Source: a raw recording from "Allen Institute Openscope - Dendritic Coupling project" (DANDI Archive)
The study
Awake, head-fixed mice, free to run on a wheel, saw Gabor-patch sequences and natural movies whose learned patterns were sometimes violated. The collection was made to test whether coupling between apical dendrites and somata depends on how well input matches prediction.

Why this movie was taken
It samples a Gabor session ('rotate' block) in area AM of male mouse 656228 (Cux2-CreERT2;Camk2a-tTA;Ai93, 109 days). Layer 2/3 pyramidal neurons express GCaMP6f (brighter when calcium rises). Two simultaneous two-photon planes: left, nominal 50 µm, aimed at apical dendrites (may include upper somata); right, nominal 144 µm, aimed at cell bodies. Bright cells may ghost at the same spot in the other panel. Four 0.3 s Gabor images plus 0.3 s blank repeat every 1.5 s throughout; surprise sequences 7.8–12.0 and 25.8–30.0 s. Mean running speed (cm/s) per 2.5 s from 0 s: 9 0 0 1 13 9 9 3 9 0 11 10 11 10 1 0 12 5 6 0. 160 frames, 0–50.12 s, each averaging 3 raw frames (9.5 Hz), so single images are barely resolved. Motion-corrected and denoised by the authors; fixed contrast per panel, gamma 0.7. Scale not recorded; view may be rotated or mirrored.

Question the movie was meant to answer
How does activity in each plane vary over time, and does it relate to regular or surprise sequences or to running?

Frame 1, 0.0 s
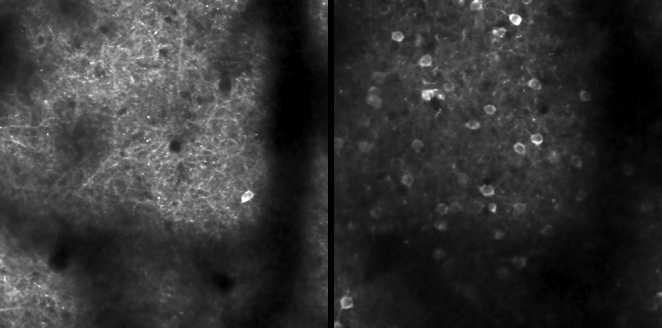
Layer 2/3 pyramidal neurons of the higher visual area AM are imaged at two depths. The shallow plane cuts through a dense mesh of fine processes, mostly apical tuft dendrites, which in visual cortex receive much of the long-range feedback. The deeper plane cuts through scattered cell bodies, where feedforward and local input is integrated and spikes are generated near the axon's start. Spikes open voltage-gated calcium channels, so GCaMP6f in the soma mainly reports firing; in dendrites, it can report backpropagating spikes, NMDA-receptor input or local dendritic spikes. The experiment asks whether the two compartments change together when a learned Gabor sequence is violated, or whether running accounts for the changes.

Most somata are rings around dark nuclei, so the sensor is still excluded from the nucleus, as expected in healthy cells. A few are much brighter than their neighbours, but one frame cannot separate recent firing from higher expression. One bright soma sits in the dendritic plane, probably a superficial layer 2 cell; the faint ring at the matching spot below may be its ghost. Wide dark bands are probably shadows of surface vessels. The mouse is running at about 9 cm/s during regular sequences, so this is not a resting baseline.

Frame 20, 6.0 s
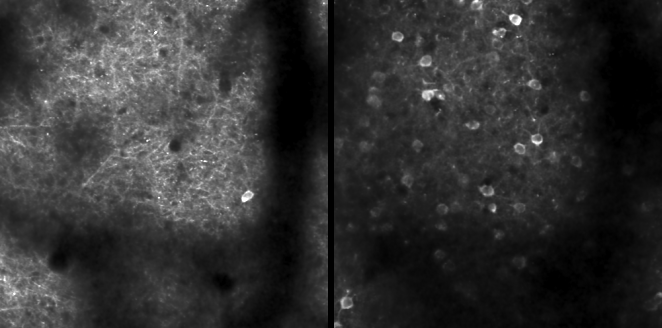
One layer 2/3 soma near the middle of the deeper plane fires a burst that soon ends. Its GCaMP6f signal is already raised at the start, peaks near 0.6 s, falls to about half by 1.3 s and leaves only a faint ring after about 2.5 s. That fits spikes stopping while pumps and exchangers clear calcium and the fast sensor unbinds it. No comparable rise returns by 6.0 s despite several more regular sequences, so this cell is not reliably driven by each repeat. It dims around when running stops, but one cell and 2.5 s speed averages cannot link the two.

Most other somata, including the brightest, barely change, so their brightness probably reflects expression or resting calcium more than new bursts.

In the dendritic plane, two short processes beside a dark gap near the top and several spots to one side light together at 1.9 s and are nearly back in the mesh by 2.5 s. Such synchrony suggests branches of one tuft. They peak as the soma is fading, so this soma is not their obvious source. A second group, in the corner beyond the vessel shadow, brightens at 5.0–5.7 s with a knob-like structure at the matching spot in the deeper plane; this could be one process crossing both planes or a ghost. No surprise has occurred yet.

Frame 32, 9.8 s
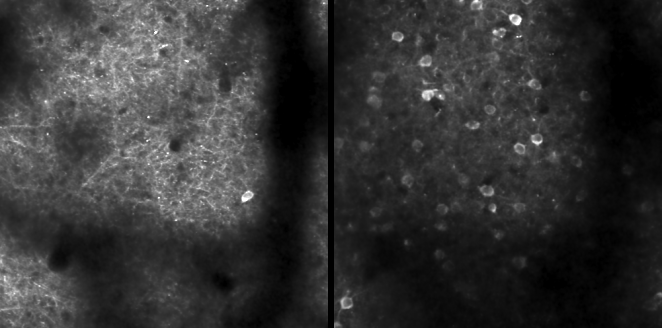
The first surprise sequences bring no shared response in either compartment. From 7.8 s on, the dendritic mesh and most layer 2/3 somata, including the superficial one, hold nearly steady GCaMP6f signals while the mouse barely moves (about 1 cm/s).

Activity is sparse instead. At 9.5 s part of the dendritic group that fired at 1.9 s lights again: one process beside the dark gap and the nearest side spot jump within about 0.3 s and are still bright at 9.8 s, with a separate point also lit. The other process beside the gap and the outer spots stay at their usual level. Calcium entry limited to some branches would look like this, as would two cells that usually fire together. Local synaptic input, a dendritic spike or a backpropagating spike could each cause it. The same sites fired during regular sequences, and another short segment was bright at 6.0 s, so such events are not specific to surprise.

The middle soma, whose burst ended earlier, stays a faint ring apart from a slight rise at about 7.9 s, then begins to brighten at 9.8 s, just after the dendrites, probably from a few spikes. Nothing visible connects them.

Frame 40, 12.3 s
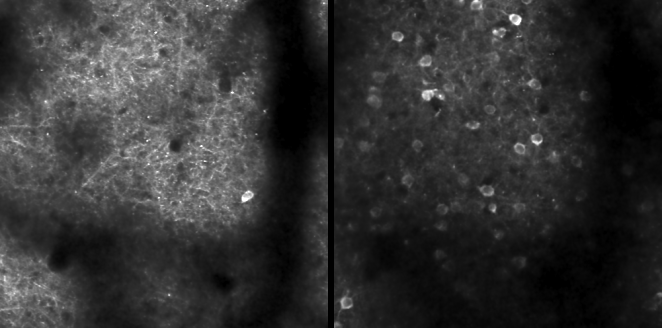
The surprise block ends and the mouse runs again (about 13 cm/s on average from 10 to 12.5 s), yet neither compartment shows a shared calcium rise. Most layer 2/3 somata and the bulk of the dendritic mesh hold steady GCaMP6f signals, so neither running nor surprise visibly recruits this population as a whole.

The middle soma's modest calcium rise is brief. It peaks at 10.1 s, is down to about half by 10.4 s and is a faint ring by 11.3–12.3 s, as expected if a few spikes were followed by calcium clearance. It falls while surprise sequences continue and running resumes, so neither sustains its firing.

The short dendritic processes lit at 9.5–9.8 s are largely dim by 10.1 s, confirming a subsecond transient. They had peaked about half a second before the soma, so spikes backpropagating from this cell are an unlikely cause. At 12.3 s several separate points brighten in the shallow plane, beside and beyond the vessel shadows. They are probably small dendritic segments, spines or axonal boutons with local calcium entry. Their timing just after the last surprise may be coincidence.

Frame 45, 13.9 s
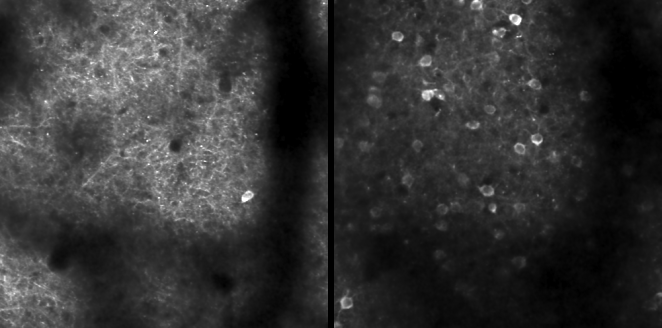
Calcium clears from several small structures in the dendritic plane while regular sequences continue and the mouse runs at about 9 cm/s. The point beside the small vessel shadow and two points nearer the middle of the plane stay bright until about 12.9 s, weaken by 13.2 s and are largely lost in the mesh by 13.6–13.9 s. Holding for over half a second suggests repeated calcium entry rather than a single spike, because GCaMP6f usually fades within a few hundred milliseconds of one. Their similar time course could mean they belong to one cell's branches or one axon, but no connection is visible.

Activity is not simply shutting off: a short process near the top of that plane is brighter from 13.2 s and stays so at 13.9 s. The superficial soma and most deeper somata hold steady. Calcium events therefore continue to turn over locally under regular input, still with no population response to running or to the end of surprise.

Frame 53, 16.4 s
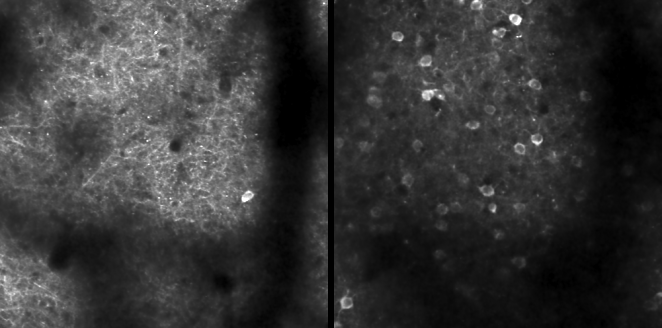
One short process near the top of the dendritic plane shows separated calcium events rather than one sustained elevation. Bright at 13.9 s, it weakens by 14.2 s, is dim at 14.8 s and stays well below its earlier level through 15.8 s, then is bright again at 16.4 s. Calcium was therefore probably cleared and then re-entered the same site. Regular sequences repeat every 1.5 s, yet the process is not comparably bright one cycle after 13.9 s, so it does not answer every repeat. Intermittent synaptic input, a local spike or occasional backpropagating spikes could each explain this. Two small points lower in the same plane also begin to brighten by 16.4 s, probably from separate local entry.

No soma in the deeper plane bursts in this interval. The middle soma, the superficial soma and the brightest deeper somata hold within a few percent of their earlier level, and so does the overall mesh, while the mouse keeps running at about 9 cm/s. Sustained running therefore still recruits no shared response, although isolated spikes in single cells could pass unseen.

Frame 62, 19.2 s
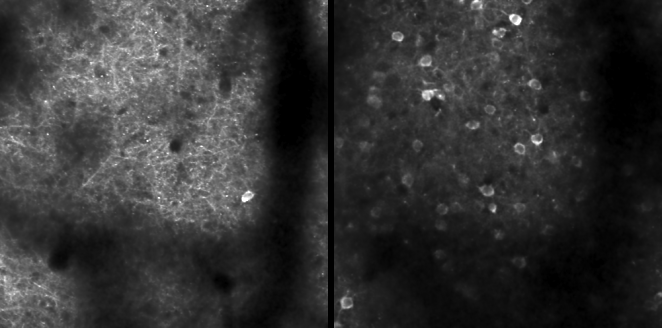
A cluster of dendritic segments takes up calcium together again. The two short processes beside the dark gap and the spots to one side, which fired together at 1.9 s and partly at 9.5 s, begin to brighten at 17.3 s, peak at 17.7 s and are nearly back in the mesh by 18.3 s. The return of the same set suggests branches of one tuft crossing the plane, perhaps invaded by a backpropagating burst or a dendritic spike, although shared input to separate cells is possible. The intermittent process nearby has faded by 17.7 s. Just before this, near 16.7 s, processes in the corner beyond the vessel shadow and two small points lower in the plane had brightened briefly.

In the deeper plane, the middle soma is still faint at 17.7 s, bright at 18.3 s and back to a faint ring by 19.2 s, probably after a few spikes. It lags the dendritic set by about 0.6 s, much as it did near 10 s, so it is unlikely to have driven that set. A different short dendritic set at the top edge brightens with the soma at 18.3 s, but no connection is visible. Sequences remain regular and running slows on average, while most somata and the wider mesh stay steady, so neither event is surprise-driven or population-wide.

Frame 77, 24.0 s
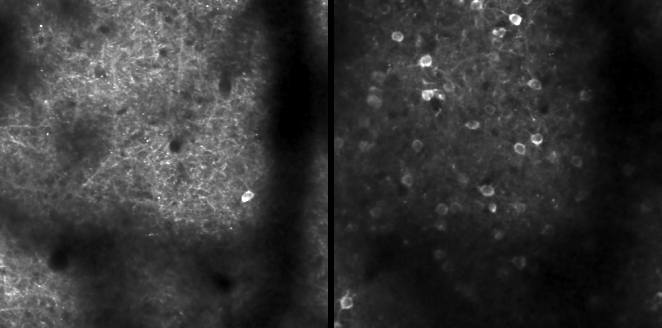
Two layer 2/3 somata change in opposite directions under the same regular input, so firing stays sparse and cell-specific. The middle soma is faint by 20.2 s, rises at 21.4 s, peaks at 21.7 s and is almost lost in the background by 24.0 s. That fits another short run of spikes followed by calcium clearance. Its rise falls in a running period (about 9 cm/s) and its fade near a stop, as at the start of the movie, but its rise at 18.3 s came while average running was only about 3 cm/s, which argues against simple locomotion drive.

A soma just above the brightest cluster creeps up from about 23 s, then is much brighter at 24.0 s, probably from a burst. The mouse is nearly still on average and the next surprise is 1.8 s away, so neither running nor violation explains it.

A separate point in the dendritic plane is bright from 23.3 to 24.0 s, probably from local calcium entry. It rises over roughly the same second as that soma, but nothing visible links them.

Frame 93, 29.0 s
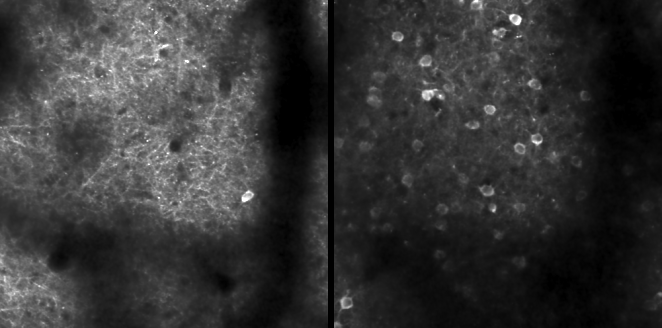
Several cells fire around the start and middle of the second surprise block, each at its own time. The soma above the brightest cluster stays bright to 24.9 s and is much dimmer by 25.5 s, so its burst ends before the surprise. The middle soma fires twice: it rises to a first peak at 25.2 s, still during regular sequences, fades to a faint ring by 27.1 s, then climbs stepwise from 27.4 to 29.0 s within the block. Its first burst needs no violation, and the second could be surprise-related or coincidence.

A soma cut by the corner of the deeper plane gives the sharpest rise here. It jumps at 27.7 s, stays bright at 28.1 s and is nearly back by 28.7 s, while the soma beside it stays steady.

The dendritic set beside the dark gap, with its side spots, is ordinary at 28.7 s and bright at 29.0 s. It has now fired at 1.9, 9.5 (in part), 17.7 and 29.0 s, twice under regular input and twice under surprise, so violation is not required. The recurrence strengthens the case for one tuft. The middle soma is also high at 29.0 s, but its climb began over a second earlier, so a link is only a guess. Running averages about 10 cm/s, and most somata and the wider mesh stay steady.

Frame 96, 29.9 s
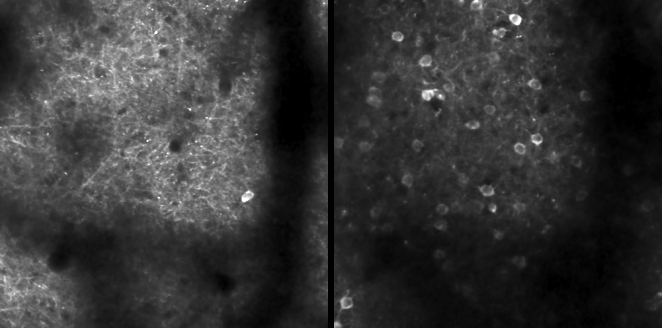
The tuft-like group of dendritic segments and the middle layer 2/3 soma lose calcium together, as expected if both had just finished a brief burst. The processes beside the dark gap and the spots to one side are still visible at 29.3 s and largely back in the mesh by 29.6–29.9 s. Over the same time the soma falls from its 29.0 s peak to a faint ring. Both declines fit the end of calcium entry followed by clearance, and both occur within the surprise block with running near 10 cm/s, so neither condition sustains the activity.

The shared fall alone does not make them one cell. When these segments lit at 1.9 s the soma was already fading from its own burst, and at 9.5 and 17.7 s it was faint and brightened only afterwards. Such variable order is easier to explain by two cells with related input than by one soma and its tuft.

As this group fades, two other small sites nearer the middle of the dendritic plane brighten between 29.3 and 29.9 s, probably from separate local calcium entry. Most somata and the wider mesh stay steady.

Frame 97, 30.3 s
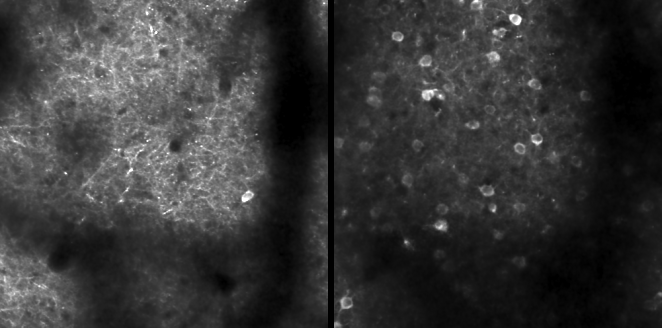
Dendrites and somata now show a calcium rise together, the clearest joint event so far. Between 29.9 and 30.3 s, two layer 2/3 somata that were faint become bright, one in the upper part of the deeper plane and one near its lower vessel shadow, with a smaller structure beside the latter. In the dendritic plane, long branched processes light up roughly above the lower soma, and a shorter set brightens near the upper one. Such a fast rise fits bursts in a few cells, with spikes probably backpropagating into their tufts. Dendritic spikes driving the somata could look the same, since this interval does not resolve which came first. The branches do not have the shape of a soma's ghost, but no connecting trunk is visible.

The last surprise has just ended and a regular sequence has begun, with running continuing at about 11 cm/s. One occurrence cannot separate a late surprise response from coincidence, and most somata stay steady, so recruitment remains sparse.

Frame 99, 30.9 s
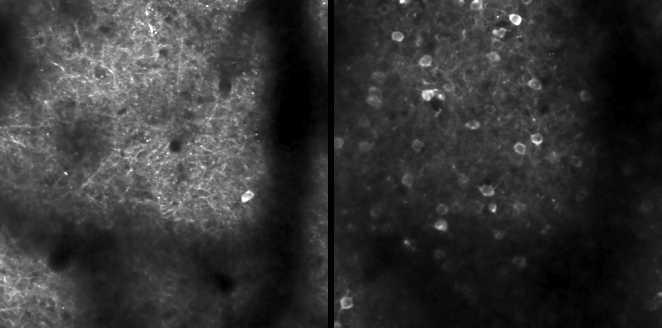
The joint burst ends in the branched dendrites and two somata, while another pair of structures stays active. The branched dendrites rise further to 30.6 s, then lose most of their signal by 30.9 s. Separate segments of the set fade together, which fits one or a few tufts more than many independent local inputs. Over the same step, the upper layer 2/3 soma nears its faint ring, and the lower soma and its small neighbour lose more than half of their rise, with the lower soma still clear. Such a matched rise and fall fits a brief spike burst shared by soma and tuft, followed by calcium clearance, although which soma owns the branches remains unproven.

The shorter dendritic set near the upper soma behaves differently. It keeps about four fifths of its rise at 30.9 s, while a soma at the top edge of the deeper plane climbs from 30.6 s and is near its maximum. The upper soma fades without this set, so the set may belong partly to the top-edge cell. A short process above the shadowed patch also brightens by 30.9 s, probably in another cell. Regular sequences and running (about 11 cm/s) continue throughout, so neither sustains the burst. Most somata stay steady.

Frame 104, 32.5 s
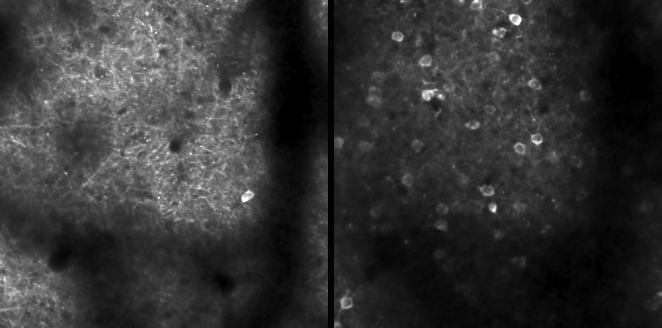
The lower layer 2/3 soma clears the last of its calcium more slowly than the branched dendrites above it. Both lost more than half of their rise in the first step after 30.6 s, but the soma still holds about a fifth of its rise at 31.8 s, when the branches are within about a tenth of baseline; it becomes a faint profile by 32.5 s. Its small neighbour is nearly gone by about 31.5 s. A soma's small surface relative to volume slows calcium extrusion, and a few late spikes could prolong the signal, so this tail does not rule out a shared cell.

A compact soma a few cell widths away does the opposite, brightening gradually from about 31.8 s to 32.5 s, probably as spikes accumulate. The top-edge soma peaks near 31.2 s and the shorter dendritic set near the upper soma stays raised with it; both fade between 31.8 and 32.5 s. Their shared, slower course makes a common cell plausible. The short process above the shadowed patch has also faded. Regular input and running (about 11 cm/s) continue throughout, so activity again shifts between individual cells while most stay steady.

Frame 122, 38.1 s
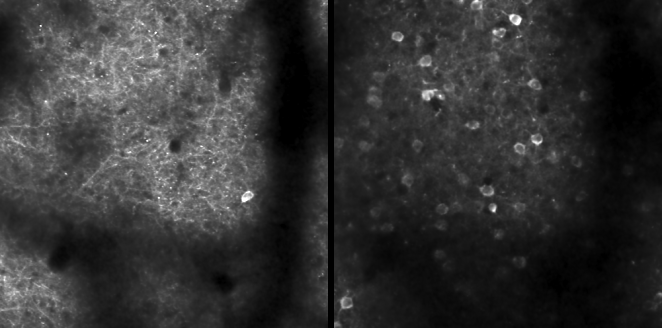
A few layer 2/3 neurons fire in staggered bursts, then the sampled population quietens. Near 33.4 s the shadow-edge soma that joined the event at 30.3 s fires again, and part of the same branched dendrite set relights with it: the stem, its upper arms and one lower segment. All are dim again by 34.4 s. This second pairing makes it likely that these branches belong to that soma. Other segments lit at 30.3 s stay dark now, so they may belong to another cell or to branches the spikes did not reach.

The middle soma peaks at 33.4 s too, dips, and partly recovers at 35.0 s before fading. The upper soma peaks at 34.0 s with the shorter dendritic set near it, and the top-edge soma follows at 34.4 s. The compact soma dims, then climbs to its maximum at 34.7–35.0 s, over twice its 32.5 s level, and declines through 38.1 s. Its two separate rises fit repeated bursts.

Input stays regular. Most bursts occur during running (about 10 cm/s), and the quieter phase follows a near stop. This fits locomotor modulation, but earlier firing near rest and steady neighbours argue against a general drive. By 38.1 s, a few small sites still brighten in the dendritic plane, so local calcium entry continues.

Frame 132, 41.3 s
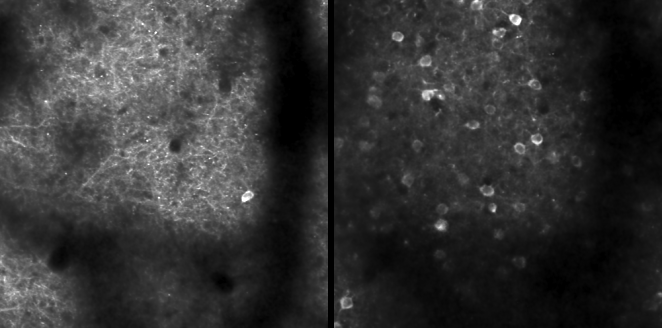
The quiet phase ends when the layer 2/3 soma at the edge of the lower vessel shadow fires a third time. It is barely detectable to 40.7 s, then bright by 41.0–41.3 s, probably from a short burst. The stem of the branched dendrites brightens with it, more weakly than at 30.3 or 33.4 s, as the soma's own rise is also smaller. Three matched events support one cell whose spikes reach its tuft with graded strength; in layer 5 visual cortex neurons, many somatic events likewise weaken toward the tuft [PMC6974354]. No connecting trunk is visible, so ownership is still inferred.

The compact soma keeps dimming from 38.1 to 41.3 s. Its decline since about 35 s is too slow for GCaMP6f decay after a single spike, so dwindling firing or slow calcium clearance is more likely. The middle soma is slightly clearer from about 40.7 s, a modest rise. The phase before was not silent: the top-edge soma rose a little near 39 s and two dendritic sites stayed bright for seconds.

The mouse was still until about 40 s, then averaged 12 cm/s during unchanged regular sequences. Running may have favoured the new burst, but most somata and the dendritic mesh stay steady.

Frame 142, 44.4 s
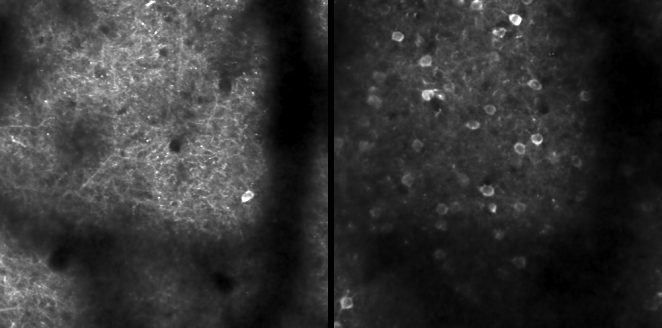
Calcium clears from the soma at the edge of the lower vessel shadow, and the middle layer 2/3 soma fires next. The shadow-edge soma drops steeply between 41.3 and 41.6 s, then fades more slowly to its faint resting level by about 43.5 s. This fits one short burst that stopped, then calcium clearance and GCaMP6f unbinding. It dims while running still averages about 12 cm/s, so running does not sustain its firing.

The middle soma, the ring-shaped cell that has fired repeatedly, stays faint to 43.5 s, jumps at 43.8 s and is already at less than half of that rise by 44.4 s. An abrupt rise and fast fall fit a single brief burst. Average running slows to about 5 cm/s in this window.

In the dendritic plane, a short set near the top brightens at 43.5–43.8 s, as it did with this soma at 18.3 s, although it stayed dark during the soma's rises at 21.7 and 25.2 s, so a link is a guess. A site at the side margin also peaks at 43.8 s, and a process at the top edge is bright from 44.1 s. Their parent cells are unknown. Sequences stay regular, and most somata and the wider mesh hold steady.

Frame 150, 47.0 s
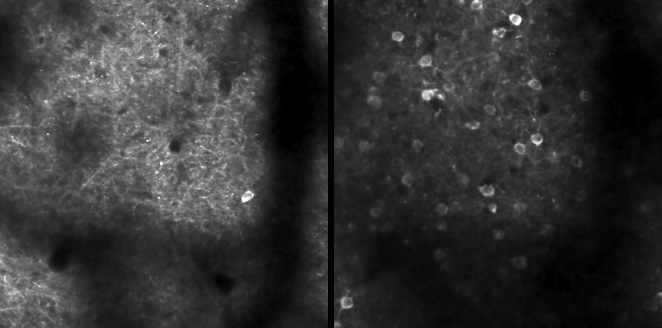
The middle layer 2/3 soma fires a second, separate burst. Its calcium from the first burst has almost fully cleared by 45.1 s, then jumps again at 45.7 s to nearly the same level, and is a faint ring once more by 47.0 s. Two short transients about two seconds apart fit two brief bursts with clearance between them, not one prolonged elevation. Two regular sequences begin in that interval, but the cell is silent at most other repeats, so it is not answering each one.

In the dendritic plane, the process at the top edge stays bright through 44.8 s and is in the mesh by 45.4 s, while the site at the side margin fades more gradually, as local calcium entry ends. A point beside the small vessel shadow starts to rise at 45.7 s, is bright by 46.0 s and stays so to 47.0 s. A plateau of about a second suggests repeated entry into a spine, a bouton or a dendrite crossing the plane.

The point begins with the soma's second burst but outlasts it, was not raised during the first, and nothing visible connects them. Regular sequences and slow running (about 6 cm/s) continue, with most somata steady.

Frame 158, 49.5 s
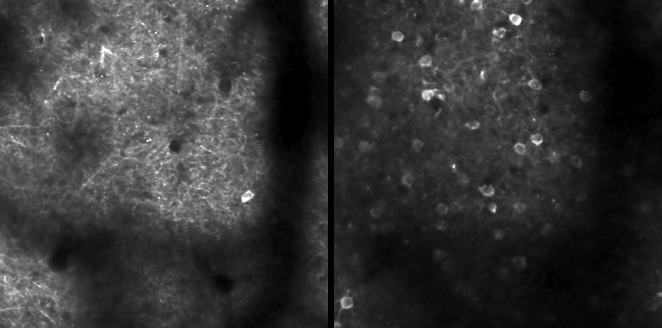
Several dendritic segments in the shallow plane take up calcium together while the mouse is nearly still on average. A bent, probably branching process near the top, a short process above the shadowed patch and a small site toward the upper margin begin to rise at 49.2 s and are bright by 49.5 s. Such a matched rise across separate segments suggests one tuft invaded by a spike burst or firing a dendritic spike, though shared input to several cells is possible.

In the deeper plane, a small elongated structure in the upper middle follows the same time course. It lacks a ring-shaped soma profile, so it may be a dendrite or trunk crossing the plane, but no connection to the tuft is visible. A small point below the middle also starts at 49.2 s and peaks at 49.5 s, slightly ahead in its rise. It could be part of the same event or a neighbouring process with related input. No soma bursts with them, so the parent cell body may lie outside both planes.

The middle soma fades further, and the point near the small vessel shadow clears by about 48.5 s. With regular sequences and no average running, neither surprise nor locomotion is needed for the new event.

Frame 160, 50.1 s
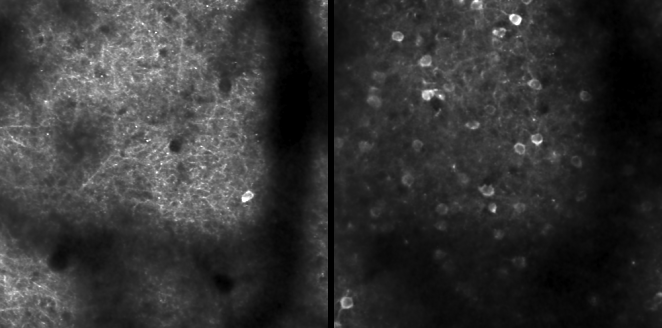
The dendritic segments that fired together at 49.5 s lose their calcium together, ending a brief event of well under a second. The bent process, the short process above the shadowed patch and the site toward the upper margin are all down to about half of their rise at 49.8 s and only faint traces by 50.1 s. Such a matched rise and fall supports one tuft, since thin branches clear calcium quickly once entry stops.

In the deeper plane, the elongated structure falls at the same rate and is nearly gone by 50.1 s, so it shares the event's whole time course. This makes a trunk or dendrite of the same cell more plausible, although no connection is visible. The point below the middle dims over the same interval, a little more slowly, so it may be part of this event or a separate process with related input.

Layer 2/3 somata and the wider mesh stay steady under regular input with almost no average running. The excerpt therefore ends as it ran: sparse, brief events with no consistent link to surprise or locomotion.

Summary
Layer 2/3 pyramidal neurons in AM combine input to apical tufts with input near the soma. GCaMP6f reports mainly spiking in somata; in dendrites it can report backpropagating spikes or local calcium entry. Throughout, most somata and the bulk of the dendritic mesh held steady while a few cells and segments fired briefly. A middle soma had its largest burst at 0.6 s and fired again many times, including 18.3, 21.7, 25.2, 29.0, 33.4, 43.8 and 45.7 s. One dendritic set lit together at 1.9, 17.7 and 29.0 s, and in part at 9.5 s. A soma at the corner burst at 27.7 s. The clearest joint event came at 30.3 s, when two somata and branched dendrites brightened. The shadow-edge soma and the stem of those branches fired together again at 33.4 s and weakly at 41.1 s. Staggered somatic bursts filled 33.4–35.0 s before a quieter phase, and a last synchronous dendritic event at 49.5 s had nearly cleared by 50.1 s.

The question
Partly. The movie shows clearly how activity varies: dendritic events are mostly subsecond and local, and somatic bursts are sparse, lasting from under a second to several seconds. Neither plane shows a population rise at 7.8–12.0 or 25.8–30.0 s: mean signal was within 0.3% of its level during regular sequences, and new events were no more frequent. The recurring dendritic set fired twice in each condition, and the joint event at 30.3 s followed just after surprise, but only once. Running gives no clear relation either: mean signal correlates only weakly with speed (rank correlation about 0.2 in both planes, not significant). Many bursts came while moving, yet a soma fired at 24.0 s and dendrites at 49.5 s near rest. In other recordings the sign of running effects varies across higher visual areas [PMC8967903]. Two surprise blocks, 2.5 s speed averages and untraced branches cannot exclude weak, cell-specific effects, and events of one or two spikes are often missed in population imaging [PMC8060029].

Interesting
1. The shadow-edge soma and the stem of the branched dendrites rose together at 30.3, 33.4 and 41.1 s, more weakly the third time, while other segments joined only the first event. They are probably one cell whose spikes reach its tuft to differing degrees; the remaining segments may be another cell's. The pairing is fairly sure, ownership is inferred. Trace the branches in a z-stack and image both compartments faster.

2. The recurring dendritic set fired at four times with no consistent somatic partner: the middle soma peaked before it once, about 0.6 s after it twice and with it once. Its soma may lie outside the deeper plane, or the tuft may be active without strong somatic firing. Recurrence is clear, the source is a guess. Label a single cell sparsely and follow its tuft and soma together.

3. Some points in the dendritic plane stayed bright for half a second to over a second (12.3–12.9 and 46.0–47.3 s), longer than most segments. They could be boutons or spines with repeated calcium entry. Duration is fairly sure, identity is not. Image at higher magnification with a structural label, or pair GCaMP with a glutamate sensor.

